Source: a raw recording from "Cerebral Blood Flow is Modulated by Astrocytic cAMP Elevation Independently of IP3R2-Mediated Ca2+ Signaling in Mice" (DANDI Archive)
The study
Astrocytes wrap the brain's blood vessels. The authors ask whether a rise in astrocyte cAMP changes vessel diameter, and whether that needs calcium release through the IP3 receptor type 2. In test mice, bPAC, a bacterial enzyme that makes cAMP under blue light, is expressed in cortical astrocytes by AAV.

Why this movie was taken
It is one of many recordings, from the control group compared with the bPAC mice; the record does not say exactly what the controls received in place of bPAC. Awake female C57BL/6j mouse, 11 weeks; somatosensory cortex from above, one-photon macroscope. Pink Flamindo in astrocytes brightens as cAMP rises; vessels are dark and single cells are not resolved. Left: fluorescence, fixed contrast. Right: smoothed change from the first 18 s (mid-grey none, white up to +12%, black down to -12%). Blue light is on from 18.9 to 19.9 s; the even flash then is light leaking into the camera. The clip is an excerpt (raw frames 231-830 of 1600), 0 to 119.2 s, with four raw frames averaged per movie frame (0.8 s). Blood volume, movement and bleaching also change brightness; motion and bleaching are not corrected. Scale not recorded.

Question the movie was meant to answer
Does cortical fluorescence or vessel appearance change after a blue-light pulse in a control mouse, and if so, when and where?

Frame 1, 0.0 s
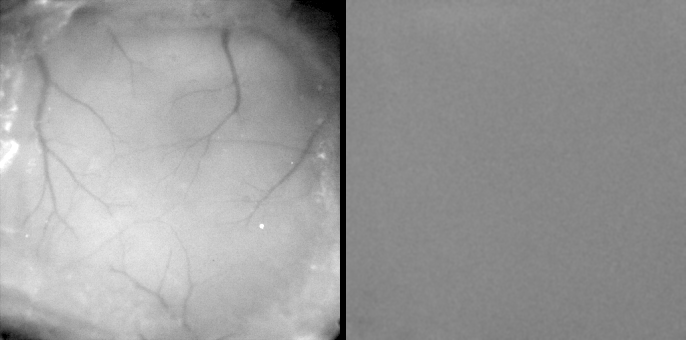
Astrocytes in this awake mouse's somatosensory cortex are at rest, their cAMP steady before the blue pulse. Their processes tile the tissue and their endfeet sheathe vessels that enter it. From other work, Gs-coupled receptors, such as those for noradrenaline, drive adenylyl cyclase to make cAMP, and phosphodiesterases break it down. Endfeet can also release signals that relax or constrict the smooth muscle of arterioles, which sets local blood flow.

Pink Flamindo reports the pooled cAMP of many astrocytes as a diffuse glow. Branching surface vessels stand out dark against it, because they lack the sensor and their haemoglobin absorbs light; arteries and veins cannot be told apart with confidence here. More blood in the tissue would therefore also dim the signal without any fall in cAMP.

The pulse at 18.9 s tests what blue light does by itself. If these astrocytes lack bPAC, as the control label suggests, light should not make cAMP directly, though heating, arousal or a visual response could still act on cells or vessels.

For now the change map is almost uniform, perhaps slightly above the baseline average, which could be early bleaching. No patch of astrocytes and no vessel stands out from its neighbours, so the cortex is quiet at this moment.

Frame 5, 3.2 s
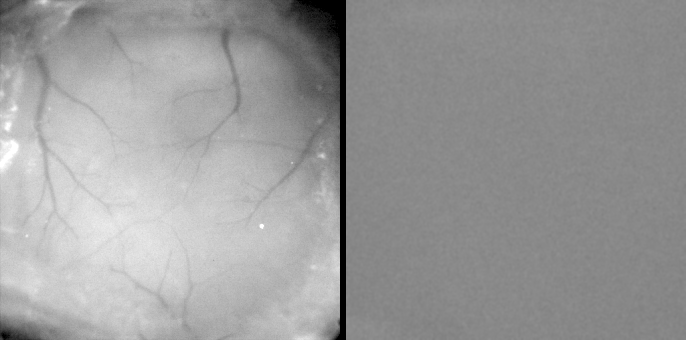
The astrocytes stay at rest over these 3 s. Pink Flamindo fluorescence wavers slightly and evenly across the whole cortex, with no patch brightening or dimming relative to its neighbours, so there is no sign of a local cAMP rise. At rest, synthesis by adenylyl cyclase and breakdown by phosphodiesterase probably stay close to balance, although a signal pooled from so many cells could hide small opposing changes in single astrocytes.

The surface vessels keep their branching pattern and show no sustained widening or narrowing. Faint traces along a few of them at about 2.4 s are gone by 3.2 s; a tiny brain movement or a brief change in vessel calibre could produce these, so they are not evidence of dilation.

The glow dips slightly and then recovers instead of falling steadily, which weakens my earlier suggestion of bleaching. Small fluctuations in blood volume or illumination fit better. This waver is part of the spontaneous background against which any response to the pulse must be judged.

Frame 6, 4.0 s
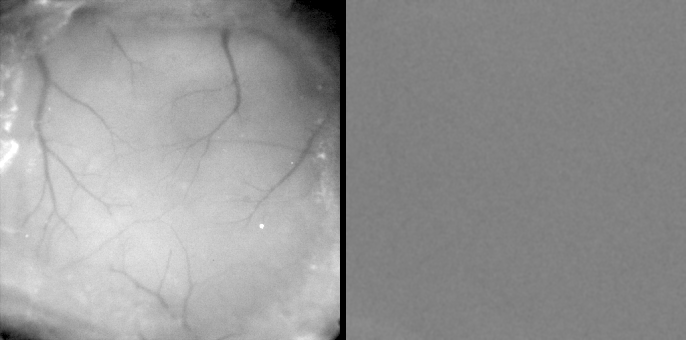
The astrocytes remain at rest, with no sign of a local change in cAMP. Pink Flamindo fluorescence drops evenly across the cortex by about 0.8%, more than undoing the small recovery at 3.2 s, so it is another and larger turn of the same background waver.

A drop this even, within 0.8 s, is probably not a fall in astrocyte cAMP. Phosphodiesterases usually clear cAMP over seconds or longer, and the whole astrocyte population would have to fall in step. As the tissue dims, the large surface vessels grow very slightly darker against it, by a few per cent of their contrast, which is close to the noise. A small gain in blood would do both, because haemoglobin absorbs the light in vessel and tissue alike, whereas a simple flicker in illumination would dim both in proportion and leave the contrast unchanged. A slight focus change could still contribute. No vessel visibly widens.

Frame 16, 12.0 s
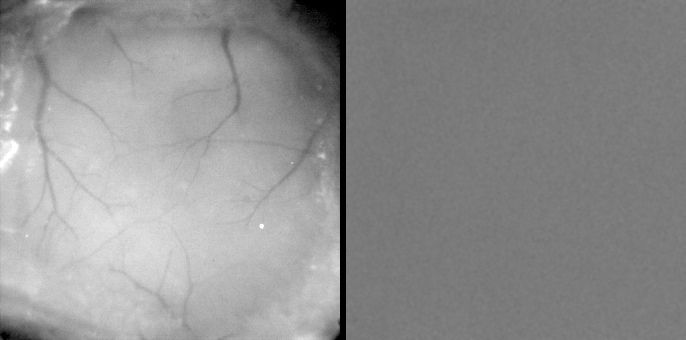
The astrocytes stay at rest, with no patch changing cAMP relative to its neighbours. Pink Flamindo fluorescence sinks slowly and evenly across the cortex, from slightly above its baseline average to slightly below, by somewhat under 1% in total. Most of the loss comes before about 9.6 s, and then the signal nearly levels off.

This drift brings bleaching back as a candidate: I set it aside too readily at 3.2 s, because a short recovery can ride on a slow loss of fluorescent sensor. A gradual rise in blood volume, or a small fall in cAMP shared by all the astrocytes as arousal and noradrenaline ebb, would also fit this slower pace. The evenness over tissue and vessels alike favours a sensor-wide or illumination cause, but does not prove it.

The surface vessels keep their apparent width, so there is no sign of dilation or constriction. Any response to the pulse must stand out from this drift.

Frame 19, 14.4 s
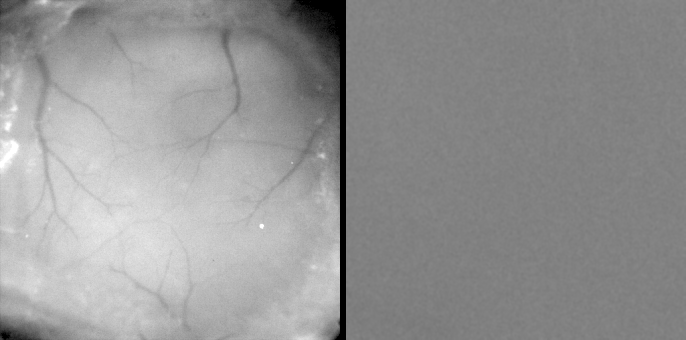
The astrocytes still show no local cAMP response, but the slow decline has reversed: Pink Flamindo fluorescence climbs evenly across the cortex from just below its baseline average to just above it, by well under 1%, mostly after 12.8 s. The blue pulse has not yet come, so this rise is spontaneous.

Bleaching cannot brighten the sensor, so it cannot by itself explain the drift I described at 12.0 s. A swing in blood volume fits both directions: as small vessels empty slightly, haemoglobin absorbs less light. In other awake mice, arterioles oscillate at about 0.1 Hz, a pace compatible with this fall and recovery, though one cycle proves little. A small cAMP rise shared by all the astrocytes, perhaps with arousal, or a change in illumination remains possible.

The surface vessels keep their apparent width, so no dilation or constriction accompanies the rise. An even shift of this size after the pulse would therefore not count as a response to light.

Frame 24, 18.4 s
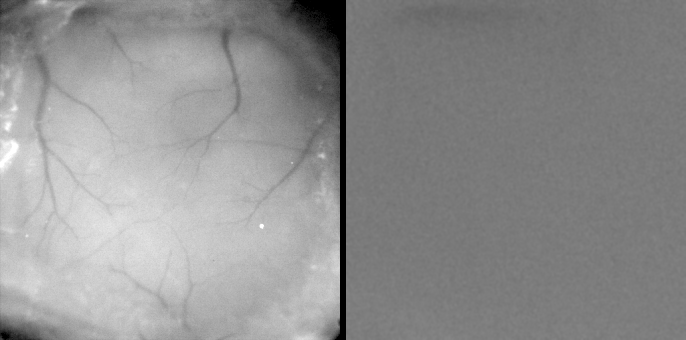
The astrocytes are still unstimulated, with no flash yet visible, but the signal over the cortex turns down again. Pink Flamindo fluorescence falls by about 0.7% across the whole field, mostly after 16.0 s, ending about 0.5% below its baseline average. This second fall, after the recovery at 14.4 s, supports a spontaneous swing. The surface vessels darken slightly against the tissue over the same seconds, so blood filling vessels large and small is a good candidate, though a shared drop in cAMP is not excluded.

For the first time the change is not quite even. From 16.8 s to 18.4 s a shallow dark band, about 1% darker than the rest, persists along one margin of the window, where brightness changes steeply. The brain makes no measurable sideways shift, so a slight tilt or change in focus fits better, as could local blood filling; a cAMP fall confined to that margin is less likely. A faint dark trace along a large vessel at 16.8 s fades by 17.6 s, so it is not sustained dilation.

Because the band precedes the pulse, its later persistence would not be a light response.

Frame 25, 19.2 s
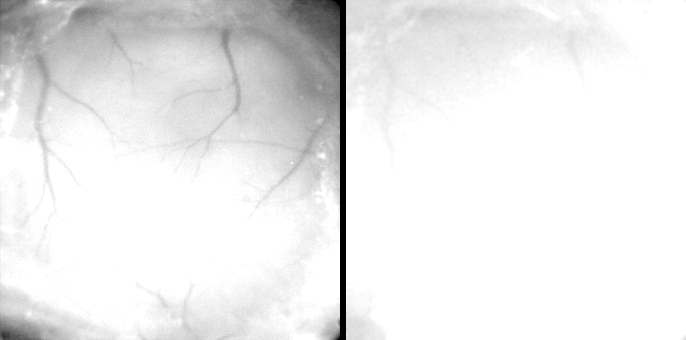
The blue pulse is now reaching the cortex, but this brightening says nothing about astrocyte cAMP. The signal jumps past the +12% limit over most of the window within one 0.8 s frame, and the vessels, which lack Pink Flamindo, brighten too. Leaked blue light, perhaps with some light-excited autofluorescence, explains this. Speed alone cannot rule out cAMP, because in a mouse of this study that does carry bPAC the sensor has already risen by about 18% within a second of the light going off; what separates the two is whether the rise outlasts the pulse.

The jump is weaker along the margin that held the dark band, so the light probably falls unevenly; this is not a map of responding astrocytes. Vessels appear as fainter traces within the change, probably because blood returns less of the blue light, so these are not dilation either.

The large vessels that remain visible keep their width. Finer branches vanish into saturation, not constriction. Any response of astrocytes or vessels, whether to heating, arousal, vision or a direct action of light on vessel muscle, is hidden until the light goes off.

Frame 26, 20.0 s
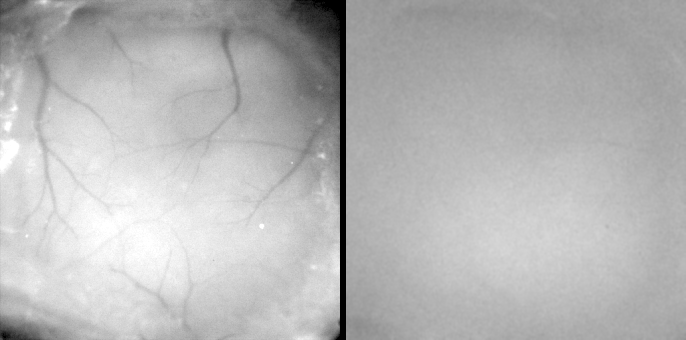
The pulse is ending and the cortex can be read again, but the brightening that remains is not good evidence of a cAMP rise in astrocytes. The signal has dropped from beyond +12% to roughly +3 to +7%, highest in the broad central zone where the flash was also strongest. Where both can be measured, it is about a third of the flash. It therefore follows the light, not any patch of astrocytes or vascular territory.

This frame averages 0.8 s, so it probably still includes the last of the pulse. Alternatively, blue light may have altered the sensor itself: Pink Flamindo is built on mApple, and the mApple-based calcium sensor R-GECO1 is strongly photoactivated by blue light [PMC3586699]. That is less likely here, because in cultured cells blue light alone changed Pink Flamindo little [PMC5544736]. A real cAMP rise is possible but less likely without bPAC. The next frames should help, since leaked light would vanish at once, while a sensor or cAMP effect would decay gradually.

Fine surface vessels reappear along their earlier paths and the large trunks keep their width, so neither dilation nor constriction is evident.

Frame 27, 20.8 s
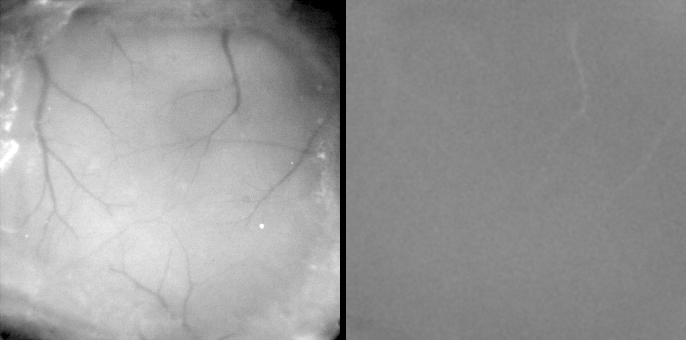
The astrocytes show no lasting cAMP rise as the blue light ends. Within 0.8 s the signal falls from roughly +3 to +7% to about 0.6% above its baseline average, and the broad central maximum disappears. In a bPAC-expressing mouse of this study the sensor is still about 18% up at this moment, so a real rise would not vanish so fast and so evenly; the excess at 20.0 s was most likely leaked light from the end of the pulse. This weakens the sensor-photoactivation idea too, unless that effect fades within a second. The remainder is within the spontaneous swing seen before the pulse.

What stands out now is vascular: a faint bright trace follows one large surface trunk, with a weaker one along the vessel nearer the side margin. Each has lost about a tenth of its contrast. Less blood in the light path would brighten a vessel this way, but so would better-oxygenated blood in a vein, since oxyhaemoglobin absorbs the sensor's red emission less, and so could a slight change in focus. The brain does not shift sideways, and the trunks show no clear change in width, so this is not evidence of constriction; persistence would make a vascular change more likely.

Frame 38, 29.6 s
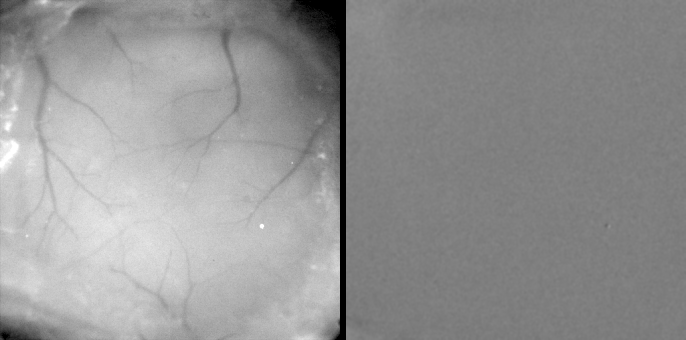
The surface vessels change briefly after the pulse, while the astrocytes show no cAMP rise. The bright trace on the large trunk persists, and from 23.2 s similar traces follow the opposite trunk and its branches, strongest near 25 s, weaker by 26.4 s and essentially gone by 28.0 s. At the peak the large trunks lose about a tenth of their contrast and some branches about a fifth. Persistence over about 5 s and spread across separate vessels make this more than the earlier flicker.

The vessels pale without clearly narrowing, so slight loss of blood or better-oxygenated venous blood fits as well as constriction. Blue light can relax arterioles directly in mice without light-sensitive proteins, leaving vein width unchanged [PMC5290324], and the extra flow could pale the veins; but no vessel darkens here as a filling arteriole should, and the dose is not recorded. One trial cannot exclude a spontaneous swing. Bright specks lose a few per cent of their contrast too and tissue brightens at two corners, so a small focus change or tilt contributes.

Pink Flamindo elsewhere stays within about 1% of baseline, ending near it. A sustained cAMP rise should still be visible 10 s after the pulse, so this supports leaked light as the source of the 20.0 s excess.

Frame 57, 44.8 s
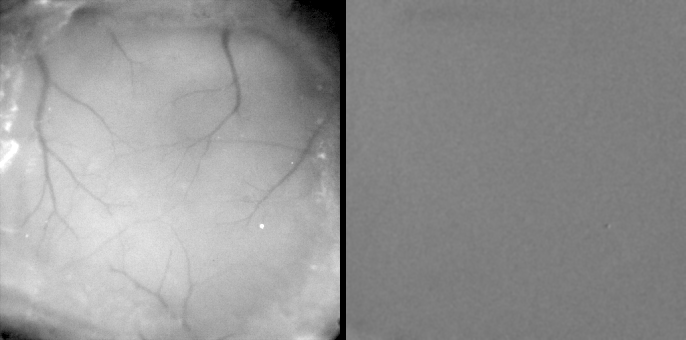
The astrocytes stay at resting cAMP through 25 s after the pulse. Pink Flamindo fluorescence wavers evenly within about 0.5% of its baseline average, less than it did before the light, and no patch of cortex rises or falls on its own. In a bPAC-expressing mouse of this study the sensor is still about 12% up at this time, so its flat course here fits astrocytes without the enzyme; a change of under 1%, or one confined to a few cells, could still be missed.

The vessels show no sustained response either. A very faint bright trace returns along one large trunk at 40.0 s and is gone by 42.4 s, with no visible change in width. Such a return, so long after the light, makes the traces at 20.8 to 26.4 s look less specific to the pulse: spontaneous changes in blood content or a slight focus change could produce both, though this one is weaker and briefer. The faint dark band at the margin also comes and goes, as it did before the pulse.

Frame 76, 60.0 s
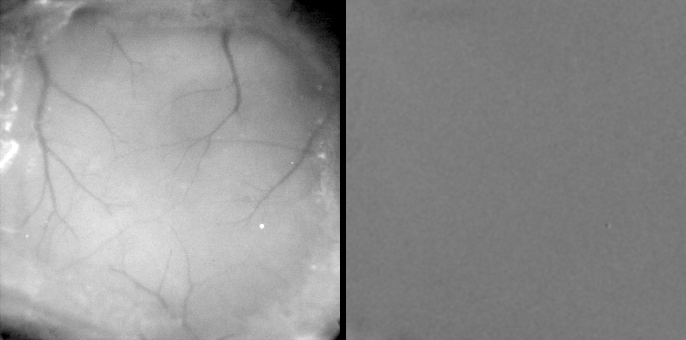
The astrocytes remain at resting cAMP through 40 s after the pulse. Pink Flamindo fluorescence ripples evenly by about half a percent every few seconds, with dips at 47.2, 49.6, 56.0 and 60.0 s and brighter moments between, all within about 0.7% of its baseline average. No patch of cortex departs from the rest, so a delayed cAMP response of any size is now unlikely. The ripple is too quick and too widely shared for astrocytes making and clearing cAMP together.

At 57.6 s a very faint bright trace appears along a long surface trunk near the window's edge, and it is gone by 60.0 s with no visible change in the trunk's width. It falls on a brighter crest of the ripple. Across these seconds vessels tend to pale slightly as the tissue brightens, which a small loss of blood shared by both would do and a flicker in illumination would not; a slight focus change could look similar. The trace's late recurrence further weakens any link between the earlier vessel traces and the pulse.

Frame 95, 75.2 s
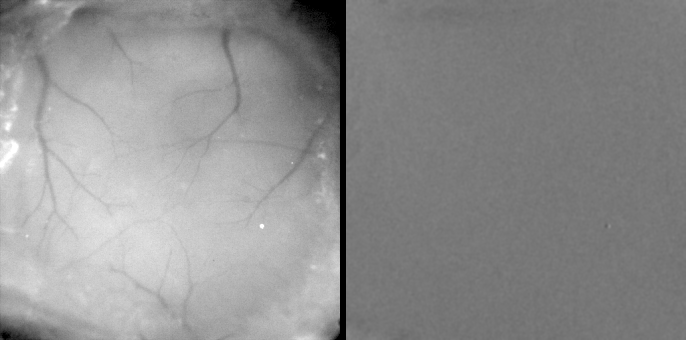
The astrocytes remain at resting cAMP through 55 s after the pulse. Pink Flamindo fluorescence keeps its quick, even ripple, between about 0.1 and 0.7% below its baseline average, with crests near 63.2, 67.2, 72.0 and 74.4 s. The average has slipped slightly since 45 s, which slow bleaching or a little more blood could explain, and no patch of cortex separates from its neighbours.

A very faint bright trace runs along the large trunk near the side margin and one of its branches at 64.8 s and fades by 68.0 s. Clearer traces return along the same trunk and its branches from 71.2 s, with weaker ones on the central trunk at 72.8 to 74.4 s, and vanish at 75.2 s as the tissue dims. The vessels have then briefly lost up to about a tenth of their contrast while keeping their apparent width. Vessels paling on the crests of the tissue ripple fits a small shared change in blood content, though a slight focus change remains possible. Neither lasting dilation nor constriction is evident.

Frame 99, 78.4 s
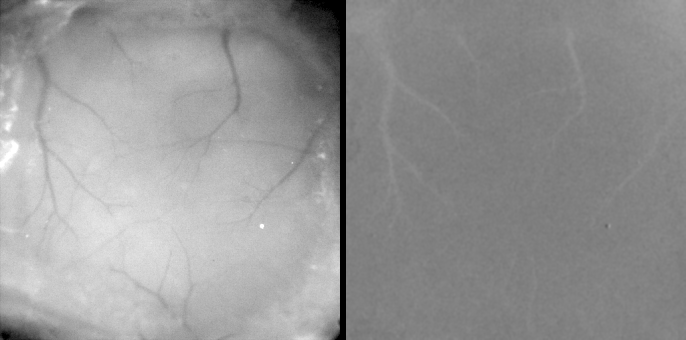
The surface vessels pale together, the most coordinated vascular change since the traces after the pulse, but it starts 57 s after the light. Faint bright traces appear by 76.8 s and strengthen steadily to 78.4 s along the large trunks on both sides, the central trunk with its side branch, and several finer vessels. By then the trunks have lost a little over a tenth of their contrast and the finer branches about a fifth. They follow the vessels' paths without paired bright and dark edges, and the brain has not shifted sideways. Bright specks fade too, but less, so a change in focus is part of it; tissue toward two corners also brightens.

The vessels do not visibly narrow. They may hold less blood, or their blood may be better oxygenated, as when flow through veins quickens. In other awake mice large draining veins lose haemoglobin early, as locomotion begins [PMC11931294], so an aroused mouse about to move could do this. Constriction is possible but has no direct sign.

Pink Flamindo over the rest of the cortex rises by about 0.7% at most, so the astrocytes show no clear cAMP rise. Vessels paling while tissue brightens suits a shared loss of blood. Such a widespread change without new light makes the traces at 20.8 to 26.4 s harder to attribute to the pulse.

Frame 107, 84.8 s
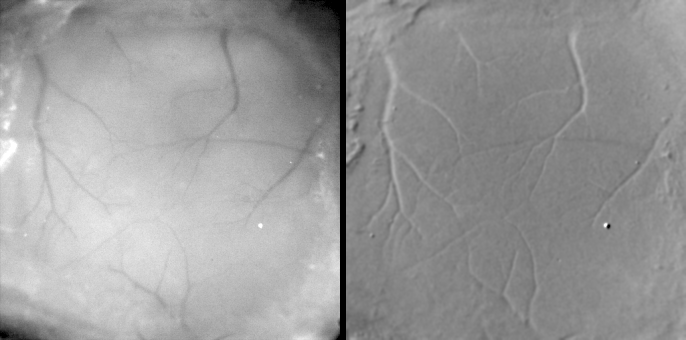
The cortical circulation probably responds as the mouse moves, 65 s after the light. The vessel paling described at 78.4 s never fully fades: it eases slightly by 82.4 s, then deepens. Between 83.2 and 84.8 s the brain and skull slip sideways together by a small fraction of a vessel's width, so paired bright and dark edges outline the vessels, the bony margin and bright specks. When that slip is undone, most vessels are still paler than at any earlier time: the central trunk and the large trunk opposite the crossing branch have lost about a quarter of their contrast, and some finer branches over a third. Displacement makes the edges but does not explain the paling.

One vessel does the reverse: the branch crossing between the central trunk and the trunk at the far margin gains about a quarter in contrast by 84.8 s, in step with the palest moment of its neighbours. A focus change alone would hardly push crossing vessels in opposite directions. An arteriole filling or dilating while veins carry faster, better-oxygenated blood fits well, since pial arterioles of other awake mice dilate within about a second of locomotion [PMC7556878]. Vessel type is still inferred, and no clear widening is resolved.

Central tissue stays within about 0.5% of baseline, so astrocytes show no clear cAMP rise yet.

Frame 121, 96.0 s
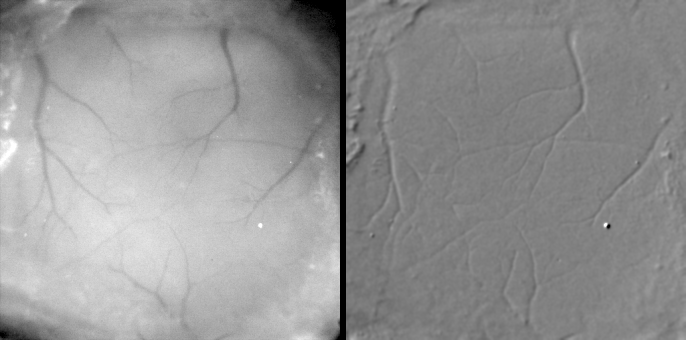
The vascular response around the movement fades, while the brain stays in its shifted position. The crossing branch stays dark through 86.4 s and is back to its resting contrast by 88.0 s, a brief arteriolar filling or dilation that reversed. The pale vessels recover over the same seconds from their peak near 85 s: the central trunk and the branches regain most of their contrast by 88 s and nearly all by 96.0 s, while the large trunk near the opposite margin stays pale to about 94 s. A short rise in flow, with an arteriole filling while veins paled as more oxygenated blood reached them, remains the best guess.

Pink Flamindo then makes its largest rise since the flash: the whole cortex brightens evenly to a plateau of +0.7 to +1.0% from 88.8 to 93.6 s, over 1% above its level before the episode, and falls back to baseline by 95 to 96 s. Noradrenaline released with movement could raise cAMP in all the astrocytes, but the quick, even fall, and swings of 1 to 2% in other control recordings, make a dip in tissue blood volume more likely. In other awake mice a brief startle raised astrocyte calcium without a detectable rise in cAMP [PMC6981284].

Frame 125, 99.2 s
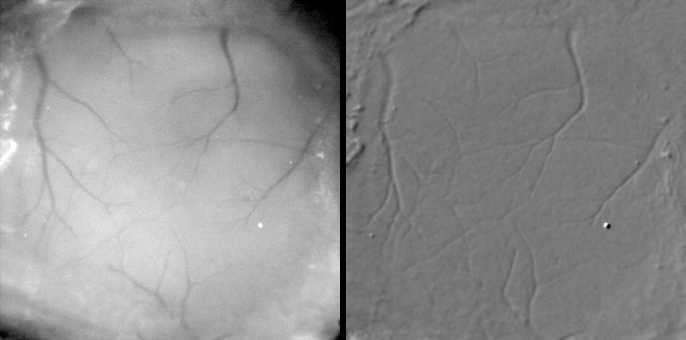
The cortical vessels probably regain a little blood over these 3 s, with no sign of an astrocyte cAMP rise about 80 s after the pulse. The large trunk near the margin, the last to recover, regains about a tenth of its contrast between 96.0 and 98.4 s, and the branches and central trunk return close to their resting darkness. The crossing branch does not change beyond its noise. The brain stays in its shifted position, so further displacement is a poor explanation, although a slight focus change could still contribute.

Pink Flamindo dims evenly by about 0.8% over the same frames. Vessels and tissue darkening together fits a small rise in blood volume, the end of the episode that began before the movement, better than a fall in cAMP. No vessel visibly widens, so this is not evidence of dilation.

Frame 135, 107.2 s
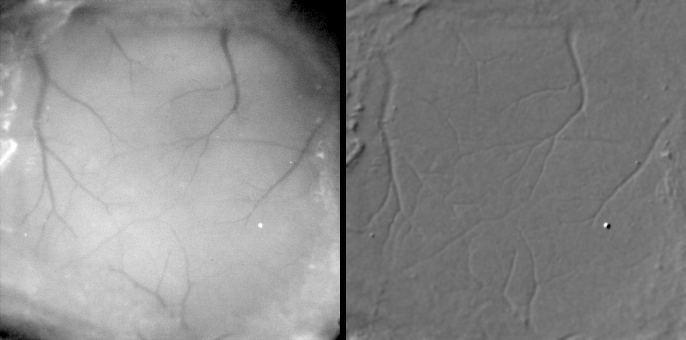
The astrocytes remain at resting cAMP almost 90 s after the pulse, with no patch of cortex separating from its neighbours. Pink Flamindo fluorescence stays about 0.7% below its baseline average until 105.6 s, then dips evenly to about 1.4% below it at 107.2 s, lower than at any earlier time. A cAMP fall shared by every astrocyte could do this, but a slow loss of fluorescent sensor with the spontaneous ripple riding on it is more likely. Other control recordings sink by a similar or larger amount over two minutes.

The vessels do not follow this dimming clearly: the crossing branch keeps only a faint trace, and the large trunks neither darken further nor widen. Refilling with blood therefore probably adds little now. The paired edges on the trunks, bony margin and bright specks hold steady, so the brain has settled in its shifted position and these edges are not ongoing constriction or dilation.

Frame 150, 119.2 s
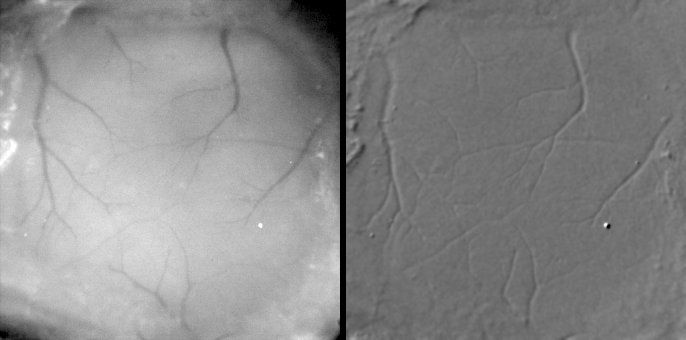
The astrocytes end the excerpt with no sign of raised cAMP, about 100 s after the pulse. Pink Flamindo fluorescence does not return to baseline: it ripples evenly between about 0.8 and 1.6% below it, averaging 1.2% below, with no patch of cortex separating from its neighbours. A decline this slow and even is probably mostly bleaching, as other control recordings also sink, though more blood or a small shared fall in cAMP could add to it.

The surface vessels keep their width, and the paired edges on trunks, bony margin and bright specks stay steady, so the brain remains shifted. That offset could mask a very small change in calibre.

Over the whole movie, the only clear signal change tied to the pulse is leaked light. The vessel traces at 20.8 to 26.4 s followed it, but stronger ones recurred without light, and another recording from this same mouse lacks them just after the pulse, so they cannot be assigned to it. In a bPAC-expressing mouse of this study the same pulse left the sensor about 18% up after a second and it sank back over some 100 s. Nothing like that happens here, which fits astrocytes without working bPAC, although small or single-cell responses could be missed.

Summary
Cortical astrocytes surround brain vessels with endfeet. From other work, noradrenaline and similar signals can raise their cAMP, and endfeet can influence arteriole tone. Here Pink Flamindo reports pooled astrocyte cAMP, while blood darkens the vessels.

Before the pulse, the tissue signal wavered evenly within about 1%. Vessels tended to pale as tissue brightened, so blood volume is a likelier cause than illumination. The pulse brightened tissue and vessels together at 19.2 s; most of this was gone by 20.8 s, as expected of leaked light. The astrocytes then showed no clear cAMP rise through 119.2 s, and the signal ended about 1.2% below baseline, probably from bleaching.

Surface vessels paled from 20.8 to 26.4 s without narrowing, which could mean less or better-oxygenated blood, with some focus change. Weaker traces recurred at 40.0, 57.6, 64.8 and 71.2 to 74.4 s. A stronger, widespread paling began near 76.8 s and peaked at 84.8 s, as the brain shifted slightly, probably because the mouse moved. One crossing branch darkened by about a quarter as its neighbours paled, and recovered by 88 s. The tissue then brightened to about +1% from 88.8 to 93.6 s. The shift remained to the end, leaving edges that are not calibre changes.

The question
The movie answers this partly. After the light went off, no change in tissue fluorescence followed the pulse beyond the roughly 1% waver seen beforehand: compare 18.4 s with 20.8, 29.6, 44.8 and 60.0 s. The jump at 19.2 s and the excess at 20.0 s followed the light field and fell at once, so they are not evidence of cAMP. A bPAC-expressing mouse of this study, by contrast, was about 18% up at 20.8 s and 12% up at 45 s.

Vessel appearance did change, faintly, along several trunks from 20.8 to 26.4 s, and was back to baseline by 29.6 s. Trunks did not visibly widen or narrow. Stronger paling recurred without light, and another recording of this mouse did not show it just after the pulse, so it cannot be tied to the light. After 84.0 s the small displacement limits width readings, but not the large contrast changes. Small or single-cell responses could be missed.

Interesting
1. The crossing branch darkened by about a quarter at 84.8 s while most vessels paled by a tenth to over a third, even once the shift is undone. An arteriole may have filled while veins carried more oxygenated blood. Confidence is moderate that the opposite changes are vascular, and low that they mark artery and vein. Imaging at two haemoglobin wavelengths, with arteries identified by flow direction, would test this.

2. Vessel paling began near 76.8 s, about 7 s before the shift. In other awake mice large draining veins lose haemoglobin early, as locomotion begins [PMC11931294], so arousal or unseen movement may have started first. Confidence is low, since a slight focus change accompanied it. Pupil and movement tracking, with two-photon diameter measurement over many episodes, would show whether the order repeats.

3. The tissue brightened by over 1% for about 5 s after the vascular episode, the largest rise outside the flash. A dip in blood volume is likelier than cAMP, because it fell back within seconds and other controls swing as much without an obvious cause; confidence is moderate. A cAMP-insensitive red sensor mutant with reflectance imaging would separate these.

